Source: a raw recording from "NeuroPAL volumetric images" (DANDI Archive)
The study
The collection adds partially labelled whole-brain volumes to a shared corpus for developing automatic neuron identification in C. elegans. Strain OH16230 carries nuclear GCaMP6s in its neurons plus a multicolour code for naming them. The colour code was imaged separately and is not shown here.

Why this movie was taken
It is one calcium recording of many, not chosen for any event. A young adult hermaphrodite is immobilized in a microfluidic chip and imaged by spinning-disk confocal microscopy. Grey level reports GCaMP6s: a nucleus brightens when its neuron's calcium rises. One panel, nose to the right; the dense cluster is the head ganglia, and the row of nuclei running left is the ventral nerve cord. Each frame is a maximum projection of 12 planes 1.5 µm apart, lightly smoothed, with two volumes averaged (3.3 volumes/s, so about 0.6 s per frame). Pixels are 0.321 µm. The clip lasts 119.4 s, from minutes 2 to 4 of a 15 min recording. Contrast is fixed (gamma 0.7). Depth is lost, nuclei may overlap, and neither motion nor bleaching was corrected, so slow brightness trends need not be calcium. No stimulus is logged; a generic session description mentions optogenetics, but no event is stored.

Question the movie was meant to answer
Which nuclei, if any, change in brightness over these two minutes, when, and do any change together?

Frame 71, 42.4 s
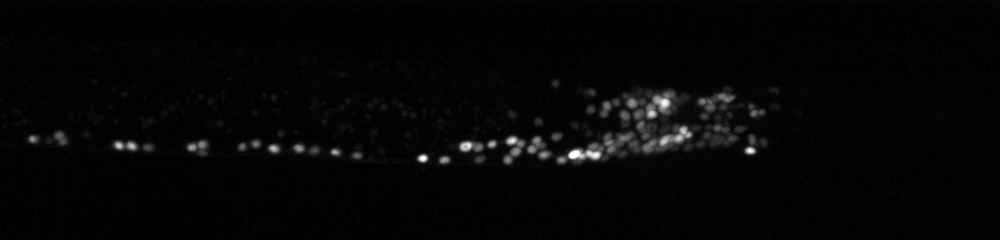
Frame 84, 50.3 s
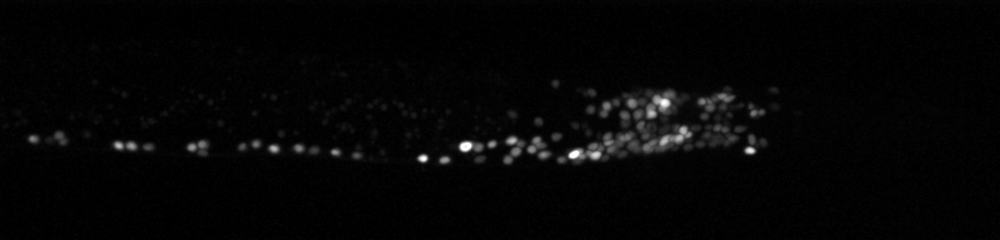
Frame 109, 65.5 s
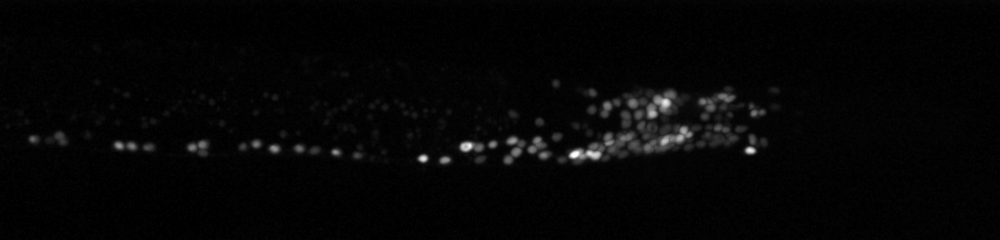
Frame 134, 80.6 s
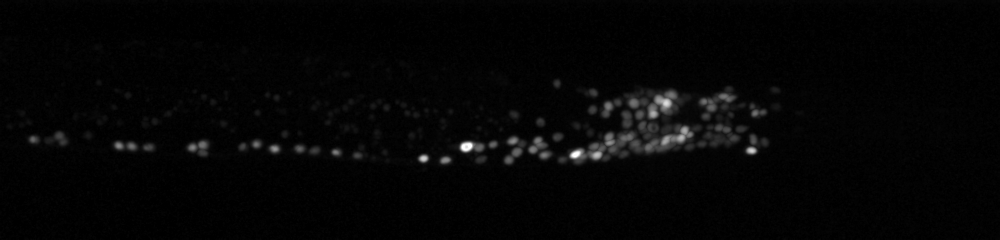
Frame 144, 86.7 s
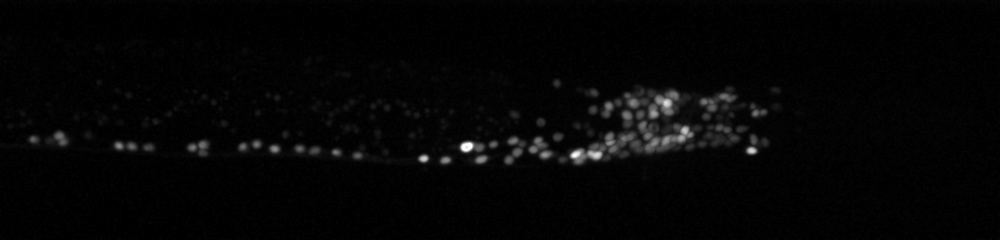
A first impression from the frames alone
A slow alternation inside the low state: the repeating cord neuron and a retrovesicular pair member appear to take turns. The notes treat these as separate private rhythms, but their times interlock. The cord neuron climbs from about 39 s and the retrovesicular cells fade by 50 s. It falls from about 57 s and they regain calcium at 62-65 s. It climbs again from about 67 s as they drop (65.5-70 s). They rise at 82-85 s, just before it peaks. It restarts near 111 s as they fade by 115-117 s. During its first ramp (0-8.5 s) several retrovesicular cells also lost calcium. That is several alternating turns, most of them without a switch between the two large states. Inference: a second antagonistic axis may be nested inside the putative forward state, perhaps a slow dorsal-ventral bending programme that lacks movement feedback. Identities are unknown, and slow nuclear GCaMP6s blurs the exact order.

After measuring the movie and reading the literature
Two motor-region neurons mostly take turns
In one worm held still, a neuron at the front of the nerve cord began each of its three measurable rises within two seconds of another neuron nearer the head starting to fade, but the reverse turns do not line up as well, a second worm showed no such pair, and neither the names of the cells nor any link between them is known.

Tests the claim needs but which cannot be run here are cell naming, muscle side, and lagged correlation over all 15 minutes. Tests that came out weak or against it: correction for choosing the pair, timing of the reverse turns, and repetition in a second worm.

What is seen is this. A neuron at the front of the ventral cord ramps slowly at 0-11, 39-57 and 67-86 s and restarts at 110 s. A retrovesicular neuron, with one small neighbour, fades as these ramps begin, with brief bouts starting at 61 and 82 s. Cord rises at 38.8, 66.7 and 110.3 s lie within 1.8 s of falls at 40.6, 65.5 and 110.3 s: 3 of 3, p = 0.008. The opposite turn is loose: only 1 of 3 cord falls has a partner rise within 2 s, and only 3 of 5 partner falls are followed by a cord rise. At 82 s the partner rises while the cord neuron stays up. This is therefore not a strict see-saw.

The signals are real. Unregistered pixels, the unsaturated rim and an unmixed partner trace all keep the negative relation, and it survives removal of time, shifts and mean activity (partial r = -0.79). Maximum projection mixed the partner with another nucleus, giving false high-state activity, but cannot create antiphase between distant cells. Averaging two volumes only blurs timing to about 0.6 s. Excerpting matters more: two minutes of fifteen hold few turns, so a chance run is possible.

Statistics are mixed. The simple low-state test gives p = 0.006, but after correction for choosing among partners p is 0.065 or 0.041, depending on the cord region used, and 0.444 or 0.278 away from switches. Of all active pairs, 87 of 741 are equally negative in the low state. In the second movie, the search that finds this pair finds no repeated equivalent, though shorter or looser scans give some negative pairs.

Two of the three matched rises follow a global switch in the same order, so a fixed sequence after switching remains a strong rival. The turn at 57-67 s is the only one far from a switch.

The nearest paper opened is Kaplan et al. (PMC7014571). It already reports nested slow rhythms in immobilized worms and antagonism of SMDD with SMDV, RMEV and VB01. It reports DB01/02 positively correlated with VB01, against a simple DB/VB reading. Left as new is only this unnamed pair's partial antiphase. The dataset record does not mention it; the source paper could not be opened. I put real timing coupling at 45% and the dorsal-ventral reading at 10%.

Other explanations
1. Independent slow rhythms that interlocked by chance over a few turns (30%). For: corrected p 0.444/0.278 in 43-85 s; 87 of 741 active pairs equally negative in the low state; pair chosen by eye; one-sided onset matching. Against: 3 of 3 cord rises within 2 s of an RV fall.
2. A fixed sequence after each global switch, RV and other forward cells early, cord neuron late (20%). For: after the switches near 30 and 100 s the order is RV first, then cord as RV and (562,160) decline at 40 and 110 s. Thus 2 of the 3 matched rises fit it. Against: the turn at 57-67 s has no switch.
3. Image artefact (<5%). The 12-plane maximum projection did mix RV rear with a nucleus at (591,155.5), which falsely raises it in the high state, but unmixing leaves the low-state result. Cells 120 px apart cannot exchange brightness by overlap. Clipping, drift and bleaching were tested and do not explain it.
4. Dorsal/ventral B-type antagonism is a subset of the best explanation (about 10%). Against: PMC7014571 reports DB01/02 positively correlated with VB01 and no significant coordination among other B neurons.

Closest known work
PMC7014571 (Kaplan 2020; opened; figures not seen). Same: immobilized whole-nervous-system calcium imaging, slow rhythms nested within forward states in SMD and DB01/02, antagonism of SMDD with SMDV/RMEV/VB01, and a spike-like forward RVG cell (VB01). The Fig. 3C caption describes peak covariograms with negative relations. Differs: its antagonism is in the head oscillators (with VB01); DB01/02-VB01 is positive; other B neurons are uncoordinated. What is left as new: only the antiphase of this unnamed cord-RV pair, in one animal.
PMC13661047 (opened): SMDD/SMDV anticorrelated in restrained worms given stimulus; other cells.
PMC5780042 (opened at passages): distributed forward rhythm generators, from behaviour and lesions; not this pair.
PMC13246447 (opened; searched terms absent): turning sequences.
PMC5780044 (not opened; abstract): A-type oscillators for backward movement.

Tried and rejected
Saturation, motion, registration and bleaching as full causes. RV rear active in the high state: largely an overlapping nucleus. Alternation of several RV cells: only RV rear and the small cell show the bouts. Partners elsewhere: 2 of 81 nuclei, (752,106) and (710,102), rise weakly at both RV bouts (1.6-3.5 noise units); no second nucleus rises at all 3 cord rises (the one entry is the cord neuron itself). This gives no clear head axis and no clear support for VB01/SMDV. Could not run: identity, full-length recording, muscle side, source paper.

